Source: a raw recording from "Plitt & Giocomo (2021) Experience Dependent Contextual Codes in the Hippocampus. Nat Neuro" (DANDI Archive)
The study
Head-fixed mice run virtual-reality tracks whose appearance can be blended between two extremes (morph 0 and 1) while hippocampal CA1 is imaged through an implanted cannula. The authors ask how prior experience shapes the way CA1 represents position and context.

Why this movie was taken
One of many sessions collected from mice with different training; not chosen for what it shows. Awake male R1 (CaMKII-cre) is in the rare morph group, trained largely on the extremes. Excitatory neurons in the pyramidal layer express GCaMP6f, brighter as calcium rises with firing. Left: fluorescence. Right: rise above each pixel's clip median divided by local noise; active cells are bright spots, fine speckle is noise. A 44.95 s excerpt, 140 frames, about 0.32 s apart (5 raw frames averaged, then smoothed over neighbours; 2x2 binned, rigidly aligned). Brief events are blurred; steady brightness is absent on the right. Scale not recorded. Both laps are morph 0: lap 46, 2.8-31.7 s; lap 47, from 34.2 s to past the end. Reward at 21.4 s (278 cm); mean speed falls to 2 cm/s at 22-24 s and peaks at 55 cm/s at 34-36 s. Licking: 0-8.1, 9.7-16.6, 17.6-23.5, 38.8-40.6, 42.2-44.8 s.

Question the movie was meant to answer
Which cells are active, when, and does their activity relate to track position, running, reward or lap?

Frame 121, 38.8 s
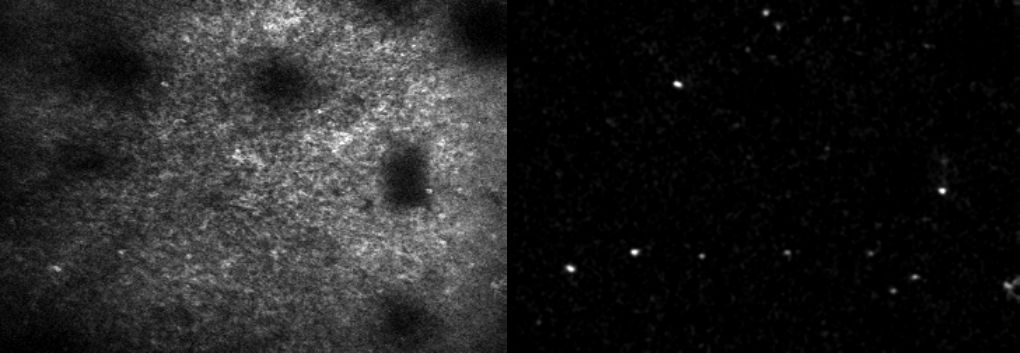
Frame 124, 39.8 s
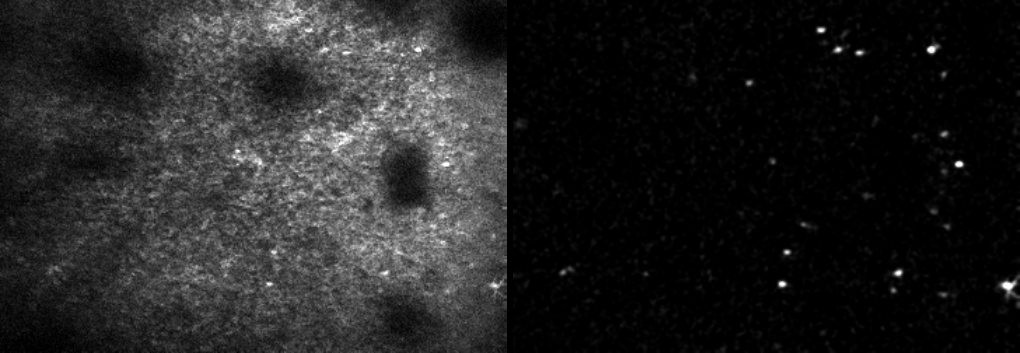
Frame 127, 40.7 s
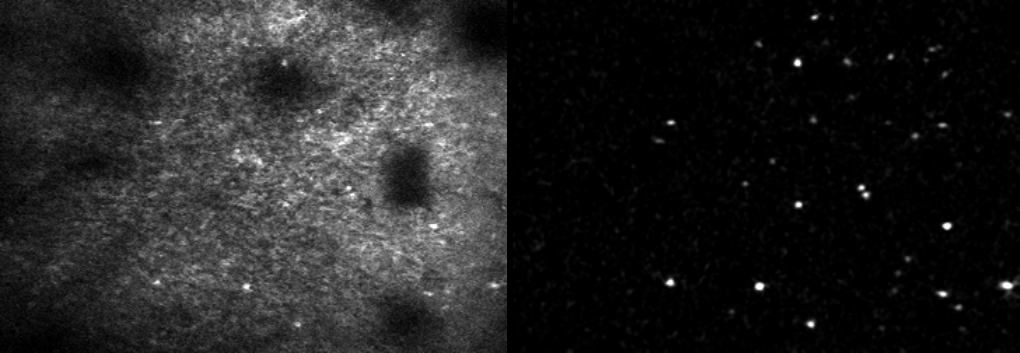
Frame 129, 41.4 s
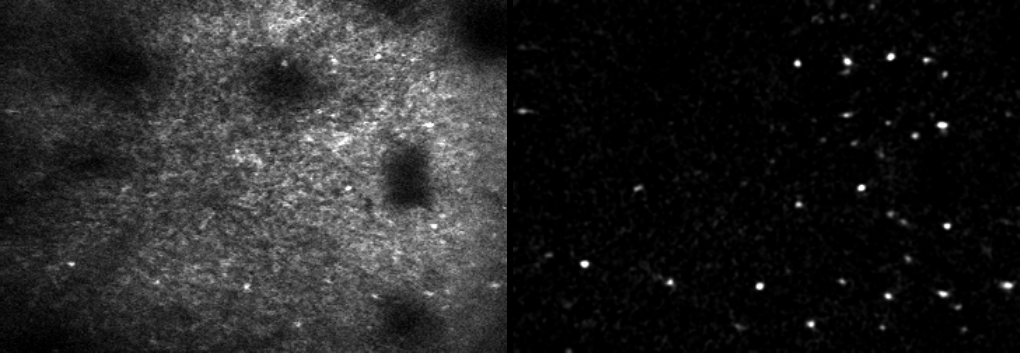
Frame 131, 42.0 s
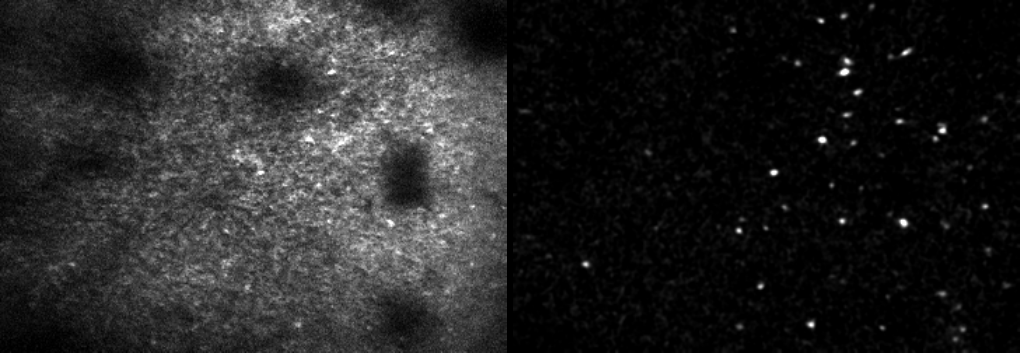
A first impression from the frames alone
Branches of one neuron glow before its cell body reaches full brightness. At 38.8 s several thin processes radiate from this site while the body is only about a third of its later brightness. By 39.8 s the body dominates, and it stays bright to about 41.4 s, longer than most bouts. Dendritic calcium leading a long somatic response would fit a dendritic spike or plateau potential, an event known to be able to create place fields. Two alternatives matter. The body may lie at the field edge or slightly out of plane and move into view. A stellate, process-first, seconds-long calcium rise is also typical of glia, although CaMKII-cre should exclude them. Smoothing over neighbouring frames limits how firmly the order can be stated.

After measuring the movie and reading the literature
Neuron's branches brighten and dim before its body
In one mouse hippocampal neuron the thin branches reached half their peak brightness about 0.3 s before the cell body and dimmed about 0.4 s before it; known slower calcium signals in cell bodies can explain this, and the movie is too coarse in time to show whether the branches really started first.

Two decisive tests could not be run: the unaveraged frames, needed to order the onsets, and the later laps, needed to see whether a place field formed, are not available.

Seen: at the right edge of the field one neuron lights up at 38.5-38.8 s with three branches around its body. Branches reach half their peak 0.32 s [0.26, 0.40] before the body, and the body fades about 0.40 s later than they do. Removing body glow or using only distant branch pixels does not abolish the lead. The body event is the widest of 307 in the clip. No registration jump or saturation accompanies the rise.

Not shown: that the branches fired first. Both compartments leave baseline in the same averaged frame, and which is brighter there depends on how regions are drawn. Averaging five frames and smoothing over neighbours treats body and branches alike, so it cannot create the lead, but it hides any order finer than about 0.3 s. The single optical plane shows only branches that lie in it, and the excerpt holds one event of this cell.

Best explanation, inferred: a sustained burst in which thin branches gain and lose calcium signal faster than the body. In all 7 clean cells, from 3 mice and 4 movies, the body outlasts its branches, and a half-second leaky integrator with no delay fits the body better than a copy of the branch trace. That supports slow bodies in general. It only partly supports the lead, which is clear in 1 of 7. The integrator predicts leads of 0.10-0.16 s in cells B and C5 that are not there, and explains 0.19-0.25 s of the 0.32 s in cell A. Simulated leads depend strongly on the assumed drive: 0.14-0.41 s if sustained, 0.04-0.07 s if front-loaded. Cell A is not merely the longest event either, since E4 is longer with an uncertain lead. An eighth cell, in the same mouse, shows a similar lead but beside a separately active spot.

Nearest known result: slower rise and decay in the soma than in dendrites of CA3 cells during virtual navigation, also reported in cortical layer 5. Astrocytes propagate from processes to soma over several seconds, too slowly for this event, and expression is driven by CaMKII-cre. Large somatic events often create no place field, and cannot by themselves be called plateaus. The source paper could not be opened.

Conclusion: the observation is confirmed in one event. Branch-first initiation is untested, at about 12%; the ordinary kinetic account is preferred at about 65%.

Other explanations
1. Calcium truly starting in the branches (dendritic spike or plateau onset) about 12%. For: real lead, 0.07-0.13 s beyond the integrator in A; long, bright event in a cell silent earlier in the clip; lead in only 1 of 7 clean cells, so not fully a general kinetic effect; a possible second case, H5. Against: both compartments leave baseline in the same frame; the three branches reach half rise within 0.16 s of each other; dendrite-to-soma spread takes milliseconds (established knowledge). A plateau starting in body and branches together is not separable from a strong burst and is compatible with the preferred explanation.

2. Body signal reshaped rather than delayed, e.g. indicator saturation in branches or non-linear response, about 10%. It would also bring half rise forward in branches. Not tested.

3. Focus or brain motion as main cause, about 5%. For: licking bout 38.8-40.6 s; slight background change at frames 126-128. Against: no jump at frames 119-122.

4. Astrocyte, about 4%. For: star shape, process-first. Against: CaMKII-cre; event about 3 s long with 0.7 s rise, whereas reported process-to-soma propagation takes several seconds.

5. Branches from another cell, about 4%. Against: they converge on the body.

Cell type (pyramidal cell with in-plane basal dendrites, or off-target interneuron) is not resolved.

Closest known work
Nearest: PMC13475495 (opened, passages). CA3 pyramidal cells, mice in virtual reality: soma transients generally rise and decay more slowly than dendritic ones, attributed to geometry or buffering; putative plateaus have half-widths of about 5.6 s at soma and 2.4 s at dendrite. Same: direction of both timing differences, long global event. Differs: CA3, apical dendrites, GCaMP8s, many events. Left as new: nothing established; one CA1 event with a lead slightly larger than a simple integrator gives.

PMC6974354 (opened, passages): layer 5 visual cortex, GCaMP6s; rise and decay slower in soma than dendrites. Other region and cell type.

PMC12483510 (opened, passages): CA1 somatic events; large ones often create no place field, and soma imaging alone cannot identify plateaus. No dendrites imaged.

PMC11089000 (opened, passages): hippocampal astrocytes, process-to-soma calcium over several seconds; much slower.

PMC6428725 (opened, passages): CA1 interneuron dendrites; no body-branch timing comparison in passages seen.

PMC10153397 (opened, passages): CA3 compartments and place tuning; no timing comparison in passages seen.

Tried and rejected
Registration or focus jump at onset: none. Saturation: none in the display. Body glow leaking into branch pixels as the reason for A's lead or for its absence elsewhere: correction leaves A at 0.37 s and B at -0.05 s, C5 at -0.02 s, G4 at -0.19 s. My first simulation, one pair of decay times and a flat drive, matched A closely but is not a test: wider parameters give 0.04-0.41 s for A-like events. Automatic search hits with leads of 1-5 s (e.g. main frame 128; other6 frames 28, 56, 90) were set aside as merged masks, inferred from the implausible lead, not each inspected. H5 (same-mouse movie, frame 87) has a lead of 0.34 s but a separate spot beside it lights at frames 83-85 and falls near its branches, so it is not counted as clean. Cells I and J3 yielded no usable branch mask. Cell A could not be matched in the same-mouse movie.

